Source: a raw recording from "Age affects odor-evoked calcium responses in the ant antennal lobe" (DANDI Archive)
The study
The authors image calcium in the antennal lobe of living clonal raider ants (Ooceraea biroi), about two weeks or two months old, to ask whether odour coding differs between nurse-like and forager-like ages. Ants receive five general odorants, two alarm pheromones or paraffin oil solvent; odours are at 3% or 48%.

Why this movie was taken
It is one recording of many in that comparison, not chosen for what it shows. A 16-day-old clonal line B worker (ie1-DsRed, ObirOrco-QF2, 15xQUAS-GCaMP6s) is given 48% 4-methyl-3-heptanol, an alarm pheromone. GCaMP6s reports calcium in Orco-positive olfactory sensory axons in the glomeruli. Right lobe; up lateral, right anterior, though the picture may be rotated or mirrored. Top row: mean of four planes 25-70 µm deep; bottom: 85-130 µm. Left: fluorescence, contrast set per row. Right: dF/F against the first three volumes (dark grey none, brighter a rise, black a fall). Forty volumes, 1.21 s apart, 0-47.18 s; odour triggered 2.4-7.4 s (raw metadata: at 3 s). Pixels 0.385 µm. Only 8 of 33 planes are used, so some glomeruli are missed. Planes are aligned in x and y only; depth shifts can cause flicker or mottling, and bleaching slow dimming.

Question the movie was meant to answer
Does calcium in the antennal lobe change around the odour stimulus, and if so where, when and for how long?

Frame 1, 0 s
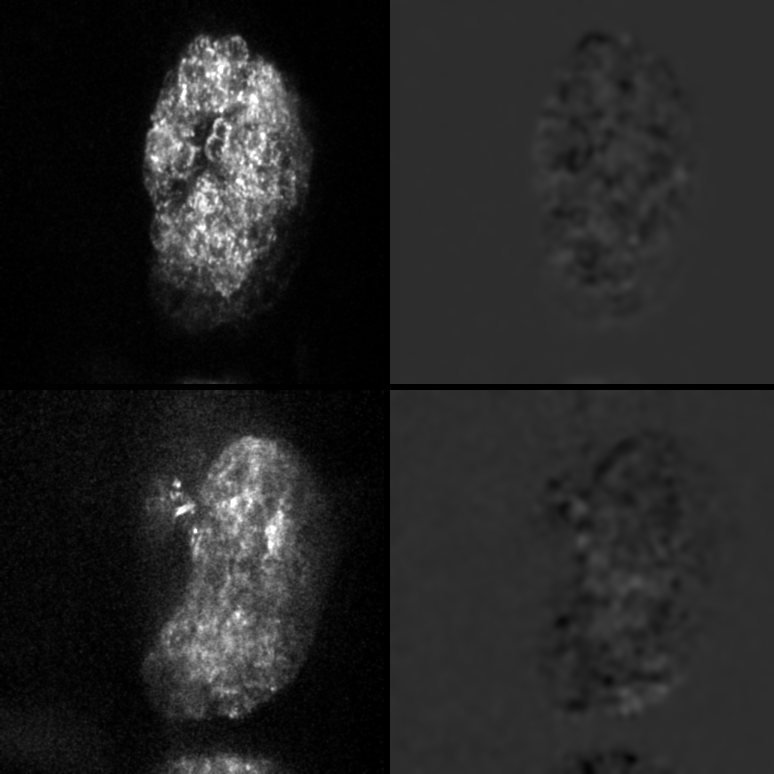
The antennal lobe is the ant's first olfactory relay, where sensory axons from the antenna end in glomeruli. In insects, neurons sharing an odorant receptor generally converge on the same glomerulus, so an odour's identity is encoded in which glomeruli become active. Each receptor forms a cation channel with Orco. Odour binding depolarises the neuron, and the resulting spikes open calcium channels at its terminals, where GCaMP6s brightens. The signal is therefore the sensory input to the lobe, not the output of local or projection neurons. The experiment asks which inputs 48% 4-methyl-3-heptanol recruits; earlier work in this species found that alarm pheromones activate only a few glomeruli.

Before the odour, the lobe is at rest. Baseline GCaMP6s fluorescence fills the shallow planes with tightly packed glomeruli, some outlined by brighter rims where axon terminals probably concentrate. Deeper, the labelled neuropil is more diffuse, with intense streaks at its edges that are probably axon bundles. This brightness mainly reflects axon density and indicator level, so it does not show which glomeruli are active. The dF/F is only weakly mottled, and no glomerulus-shaped rise stands out; because this volume belongs to its own baseline, near-zero change is expected.

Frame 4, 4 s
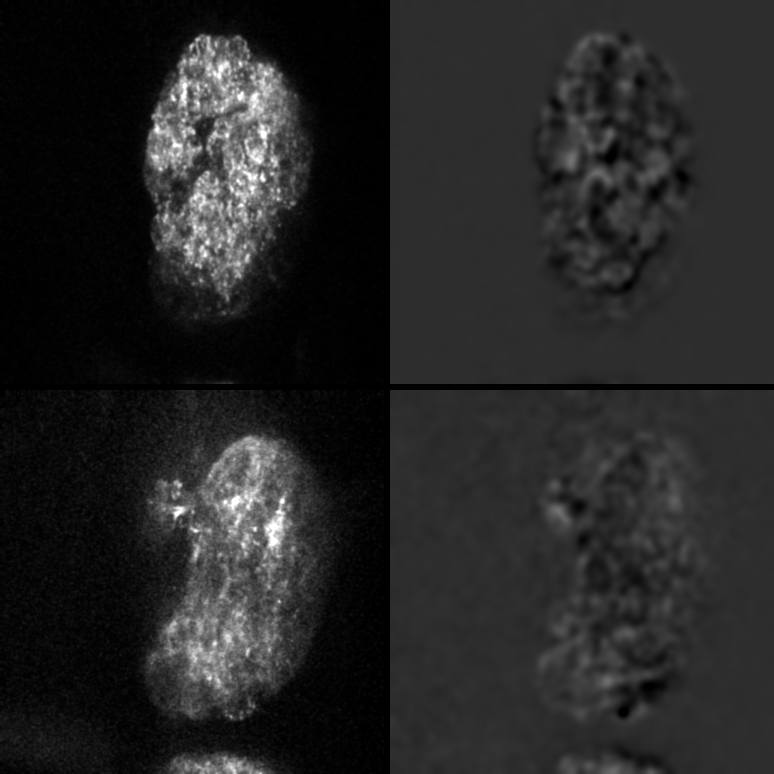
The lobe has moved in depth, and no glomerulus yet shows a convincing calcium response to the alarm pheromone. In the shallow planes, the chain of rimmed glomeruli beside the central gap fades from view by 2 s, while another rounded glomerulus becomes distinct toward the anterior side by 4 s. Sensory axons cannot rearrange that quickly, so different tissue has probably entered the sampled planes. The dF/F fits this: small rises and falls lie side by side across both depths, including at the posterior axon cluster, whereas recruited input should brighten one whole glomerulus and persist.

The shift happens between about 1 and 2.4 s, around or before odour onset. A jump at the same moment occurs in other trials, including this ant smelling ethylpyrazine and, more weakly, another ant given solvent. It therefore probably belongs to the trial itself (airflow, valve or scanning) rather than to the pheromone. It also falls within the baseline, which therefore mixes two positions. Only about 1 s of odour has elapsed, and delivery delay plus GCaMP6s's slow rise could still hide a real response.

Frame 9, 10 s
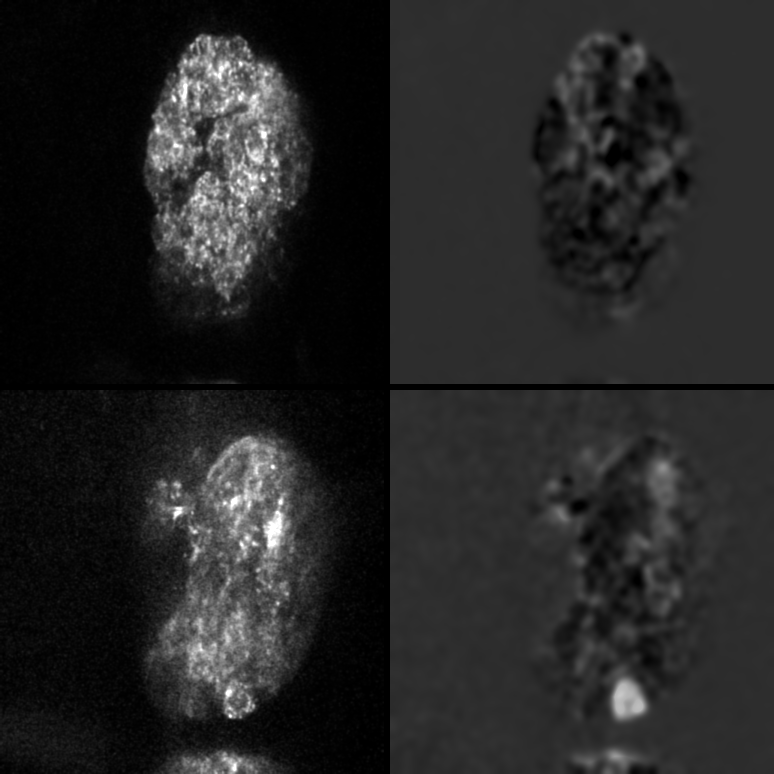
Sensory axons in one glomerulus at the medial edge of the lobe, in the deep planes, are now taking up calcium, the first convincing response to the alarm pheromone. Their dF/F rise is absent at 6 s, clear at 7 s (about 23%) and still growing at 10 s (about 73%). It fills one compact glomerulus whose speckled rim now stands out in raw fluorescence, probably where terminals are concentrated. The surrounding tissue keeps its outline and brightness, so calcium entry explains this better than another depth shift.

The rise begins about 3-4 s after the 3 s trigger and continues after the nominal odour end at 7.4 s. Odour travel and clearance, lasting receptor firing and slow GCaMP6s kinetics could all contribute, but this movie cannot separate them.

A second, weaker rise grows across the midline, where a sliver of tissue, probably the medial edge of the left antennal lobe, enters the deep planes. One patch there brightens by about a quarter from 4 to 10 s. It may be the mirror-image glomerulus, because the same place lights up strongly in another trial of this ant with the same pheromone, but part of its rise came with the earlier depth shift.

Another elongated rise builds along the anterolateral deep neuropil; it may be a further input or drift, and it is absent from that other trial. Shallow glomeruli show no matching onset, only mottling and slow darkening. So far the recruitment is sparse.

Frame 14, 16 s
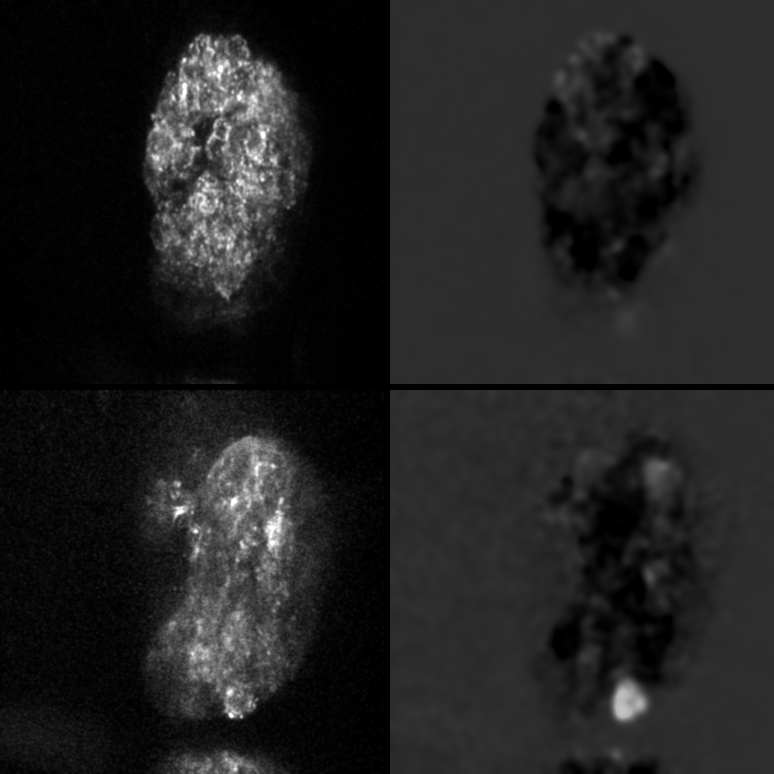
The sensory axons of the medial glomerulus reach their calcium peak at about 12-13 s, roughly 5 s after the nominal odour end, and stay high at 16 s, although dF/F slips from about 82% to 66%. GCaMP6s decay alone usually takes a second or two, so persistent firing, lingering pheromone or slow calcium clearance at the terminals probably contributes.

The lobe also moves back toward its starting depth. The rimmed glomeruli beside the central gap begin to return at 15 s and are distinct by 16 s, while the paired rises and falls at the posterior axon cluster fade. The medial glomerulus stays bright through this shift, which strengthens the case for real calcium entry. The elongated anterolateral rise shrinks to one faint patch, so much of it was probably displacement. The patch across the midline also loses much of its rise, so its share of real calcium entry remains uncertain.

Elsewhere the falls deepen and merge into broad, sometimes rounded patches at both depths, even though the lobe is nearer its starting depth at 16 s than at any time since the first shift. Displacement alone is therefore a poor explanation. Bleaching or reduced calcium at terminals through inhibition could contribute, but this movie cannot tell them apart.

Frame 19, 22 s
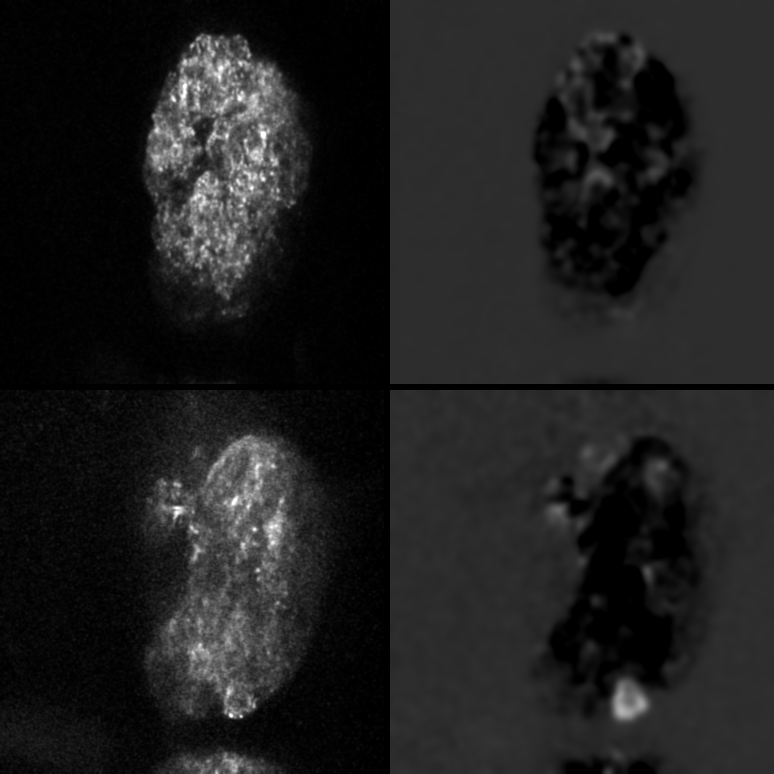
The medial glomerulus still carries a strong calcium signal nearly 15 s after the nominal odour end, but dF/F has fallen to about 45%. Part of this is not calcium leaving its axons: between 16 and 18 s the glomerulus and the neuropil around it dim by nearly the same fraction, about 12-13%, so a shared cause such as displacement or bleaching lowers the reading. Its fluorescence relative to its neighbours has hardly changed since 16 s. Continued receptor firing or lingering pheromone would explain such slow decay better than indicator kinetics alone.

The dF/F forms a ring that matches the speckled rim in raw fluorescence. The centre was already about 11 percentage points below the ring at 10 s, and the gap is similar now, so the rim does not outlast the core; terminals are probably densest there throughout.

The lobe's return towards its starting depth was brief. Between 17 and 19 s the rimmed glomeruli beside the central gap fade again, and the paired rises and falls reappear at the posterior axon cluster. The broad falls deepen until about 18 s, then slow. Steady bleaching alone would not produce this step; displacement or reduced calcium could add to it. The faint anterolateral patch weakens further, and no new glomerulus shows a convincing response.

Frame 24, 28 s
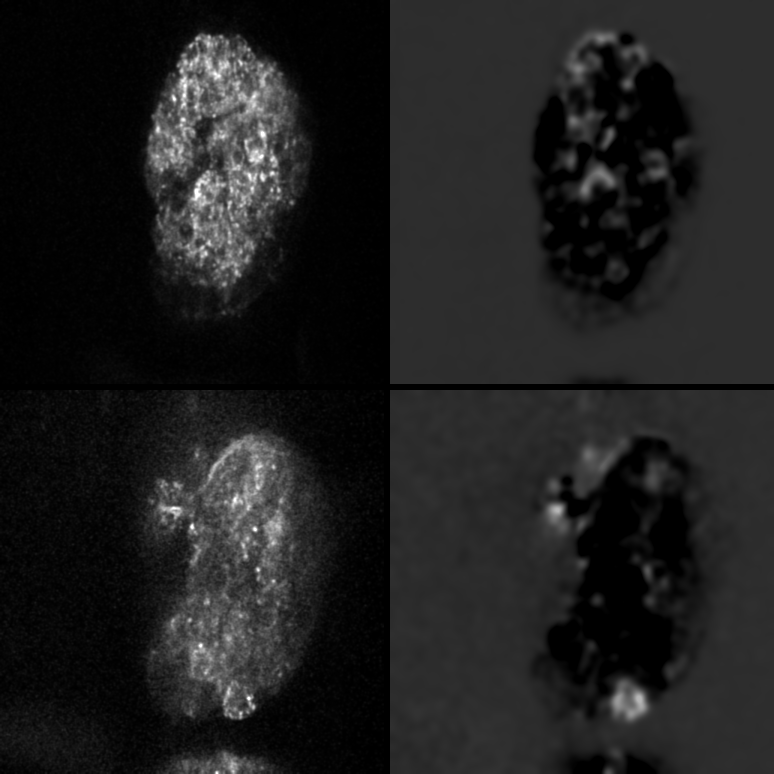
The medial glomerulus's sensory axons hold their calcium nearly steady in this interval, about 20 s after the nominal odour end. Its dF/F dips to about 40% at 23 s, rises to 47% at 25 s and returns to 40% at 28 s, while its fluorescence relative to the surrounding neuropil barely changes. Residual receptor firing or lingering pheromone probably keeps supplying calcium. The ring breaks into patches, although the speckled outline stays distinct in raw fluorescence. The bright specks change place along the rim as the lobe shifts, so the patchiness need not mean that some axons recover before others.

The lobe appears to drift further from its baseline depth, most clearly from about 24-25 s. In the shallow planes, the central gap narrows, the rounded anterior glomerulus becomes more distinct, and small dF/F rises sharpen among the falls. The posterior axon cluster brightens, but a fall still lies directly beside the rise, which favours displacement over late recruitment. The faint anterolateral patch barely changes. The convincing response in this lobe therefore remains confined to one glomerulus.

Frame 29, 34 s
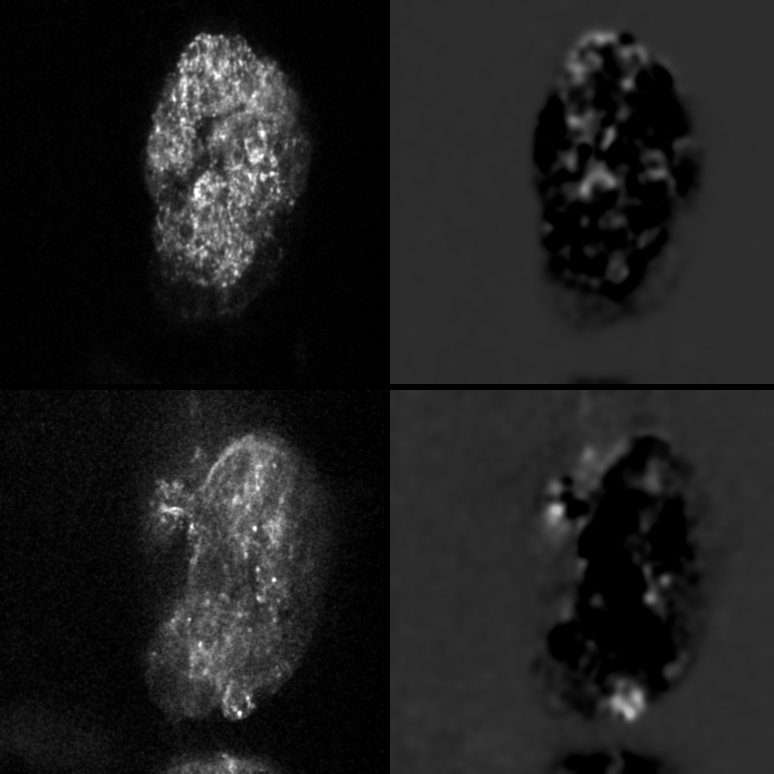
The medial glomerulus's sensory axons remain above baseline about 26 s after the nominal odour end, with only slight further decay: dF/F goes from about 40% at 28 s to 33-37% between 30 and 34 s. From 28 to 31 s it keeps nearly the same broken-ring pattern, so calcium is now subsiding very slowly, probably because residual firing or lingering pheromone continues to supply it.

At 34 s the signal is abruptly concentrated toward the medial edge and the speckled rim looks less complete. The change takes a single volume, and a spot in the anterior deep neuropil brightens in the same volume. The rounded anterior shallow glomerulus keeps its rim and its form, so the whole lobe has not clearly shifted; a brief movement while the deep planes were scanned would fit. The reshaped response therefore need not mean that one group of axons is recovering first.

The posterior axon cluster keeps its adjoining rise and fall. A rounded posteromedial fall persists in the deep planes, but displacement, bleaching and inhibition remain inseparable. No further glomerulus is convincingly recruited.

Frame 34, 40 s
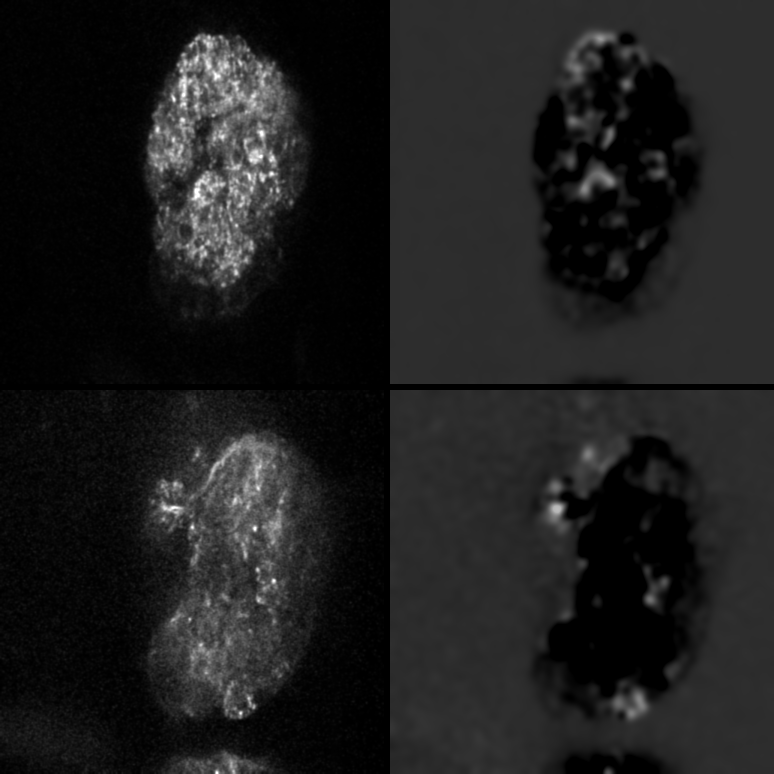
The medial glomerulus's sensory axons still hold calcium above baseline about 33 s after the nominal odour end, but the signal continues to subside. Its dF/F falls progressively from about 37% at 34 s to 28% at 35 s, 23% at 36 s and 14% at 40 s. The lopsided pattern of 34 s is gone by 35 s, when the speckled rim again looks ring-like, so it was a passing disturbance and not a selective recovery of some axons. Declining firing, pheromone clearance and calcium removal could all contribute to the decay.

Much of this drop is shared by other tissue. The neuropil around the glomerulus dims by about 15% over the same interval, against about 19% for the glomerulus itself, so the true fall in calcium is probably smaller than dF/F suggests. The falls in the deep neuropil widen and merge gradually, while the rounded anterior shallow glomerulus keeps its form, so slow bleaching or drift fits better than a sudden displacement. Deep anterior dF/F spots gather into a small persistent patch with no calcium-like onset that would mark late recruitment. The posterior axon cluster keeps its adjoining rise and fall, and no new glomerulus is convincingly recruited.

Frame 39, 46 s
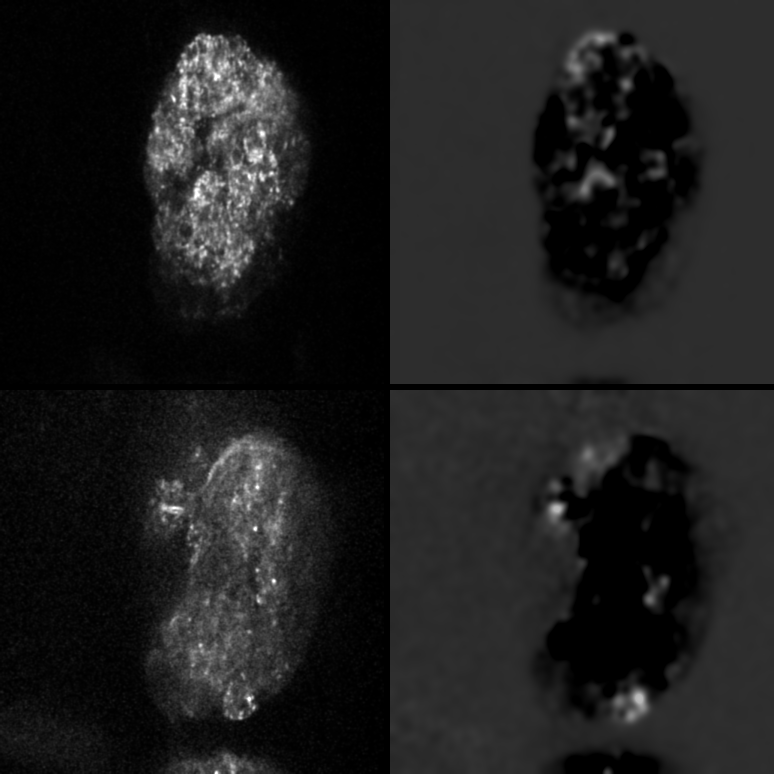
The medial glomerulus's sensory axons still hold calcium above baseline almost 39 s after the nominal odour end, and the decay has stalled. Average dF/F drifts up from about 14% at 40 s to 21% at 46 s, but this comes mostly from one bright speck on the anterior rim, where dF/F roughly doubles; typical brightness across the glomerulus is unchanged. One speck entering the sampled depth explains this better than renewed calcium entry into the whole glomerulus. Residual pheromone or continued receptor firing could sustain the plateau. Fine streaks in the deep neuropil give way to points and the lateral axon bundle thins, which also fits slow depth drift.

The posterior axon cluster keeps its adjoining rise and fall, the faint patch lateral to it changes little, and the deep anterior patch stays small. Shallow glomeruli barely change. With the recording nearly over, the convincing recruitment in this lobe remains one glomerulus, responding from about 7 s without visibly returning to baseline; unsampled planes could hide others, and weak responses could be masked by displacement.

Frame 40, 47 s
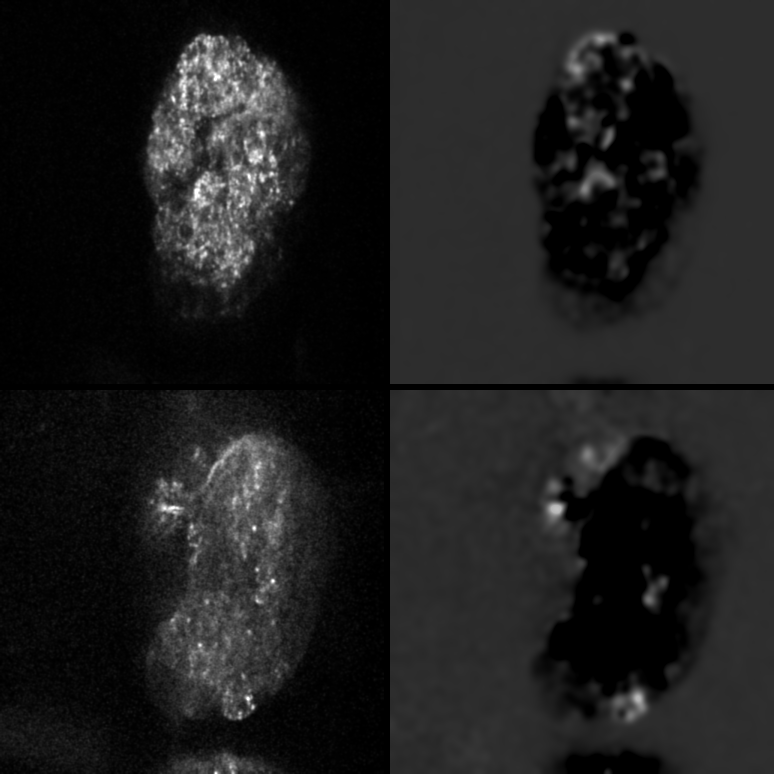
The medial glomerulus's sensory axons end the recording with calcium still above baseline, almost 40 s after the nominal odour end. Their patchy dF/F and speckled rim differ little from 46 s, so this last volume shows neither full recovery nor a new input. The posterior axon cluster brightens slightly beside its persistent fall, while the points in the deep neuropil blur back into short streaks. Such small changes fit a slight depth shift better than late recruitment.

Over the whole movie, one convincing glomerular response appears at about 7 s, peaks at about 12 s and then subsides slowly without visibly ending. At its peak the glomerulus is about 2.4 times as bright as just before the response, and at the end still about 1.4 times, although the deep neuropil around it has dimmed by a third. The decline in dF/F therefore probably exaggerates the loss of calcium, though depth drift makes the late size uncertain. Lingering pheromone or continued receptor firing probably sustains it.

Sparse recruitment agrees with earlier alarm-pheromone work in this species. In another trial with the same pheromone this ant's glomerulus responded again, and 48% ethylpyrazine did not clearly raise it, so the pheromone is the likely cause; a solvent trial in this same ant would still be needed to exclude an effect of airflow.

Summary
In the antennal lobe, axons of Orco-positive sensory neurons end in glomeruli. In insects, neurons sharing a receptor generally converge on one glomerulus, so odour identity is carried by which glomeruli are active. Receptor firing opens calcium channels at the terminals, and GCaMP6s reports that sensory input.

At 0 s no glomerulus stands out in dF/F. The lobe moves in depth by about 2.4 s, so its baseline mixes two positions; most of the other trials examined show a similar jump, so it is probably not a reaction to the pheromone. One medial glomerulus in the deep planes then takes up calcium: no rise at 6 s, clear at 7 s, peak at about 12 s (dF/F near 80%). It stays high through 16 s, although the lobe briefly returns toward its starting depth, which supports a real response. It then declines in stages, holding near 40-47% from 22 to 28 s and falling to about 14-21% from 40 s to the end. A weaker rise across the midline, from 4 to 10 s, may be the matching glomerulus of the left lobe. Elsewhere, broad falls deepen at both depths, with bleaching and probably displacement contributing. Paired rises and falls at the posterior axon cluster suggest movement rather than recruitment.

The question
Yes, calcium changes around the stimulus, convincingly in one glomerulus at the medial edge of the deep planes. Its rise starts between 6 and 7 s, about 3-4 s after the 3 s trigger, peaks at about 12 s, and lasts at least 40 s. The 0, 10, 28, 40 and 47 s frames show its absence, strong response and incomplete decay.

Other trials strengthen the link to the pheromone. This ant, given 48% 4-methyl-3-heptanol in another trial, responded in the same glomerulus from about 6 s, peaking at 12 s; 48% ethylpyrazine activated other places instead. Solvent in another ant gave only weak, diffuse changes. A solvent trial in this ant is still missing. The end of the response was not reached, depth drift makes its late size uncertain, unsampled planes could hide other inputs, and one ant says nothing about age.

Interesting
First, the glomerulus's calcium outlasts the nominal odour by almost 40 s, far beyond GCaMP6s decay. In flies, most glomerular sensory-axon responses fall quickly after the odour and reach baseline within a 20 s recording [PMC5960692]. Relative to the dimming tissue around it, more than half of the peak rise remains at 47 s, so dF/F probably understates the persistence. In the other pheromone trial the response was larger yet had almost returned to baseline by 47 s, so the duration varies. Receptor neurons may keep firing, or pheromone may linger at 48%. Ants stay attracted to this compound beyond the first minute of exposure [PMC9941220], but a link is a guess. I am fairly sure of the persistence, but not of its cause. Measuring odour clearance, recording from the antenna and repeating at 3% would separate these.

Second, the responding glomerulus is hard to distinguish at 0 s, then shows a speckled rim. The dF/F ring is already present near the peak and its centre fades in parallel, so there is no sign that the core recovers first. Terminals may be concentrated peripherally, with low resting calcium. Confidence is moderate. High-resolution anatomy with a calcium-independent axon label would test this.

Third, the neuropil develops widespread falls, about a third in the deep planes and a quarter in the shallow ones by the end. Falls of about a fifth also occur with solvent in another ant, so much of this is not pheromone-specific. A steeper step at 13-18 s is missing from this ant's other pheromone trial, which makes lateral presynaptic inhibition less likely than bleaching plus displacement. Confidence is low to moderate; a calcium-insensitive reference and GABA receptor blockers would help decide.

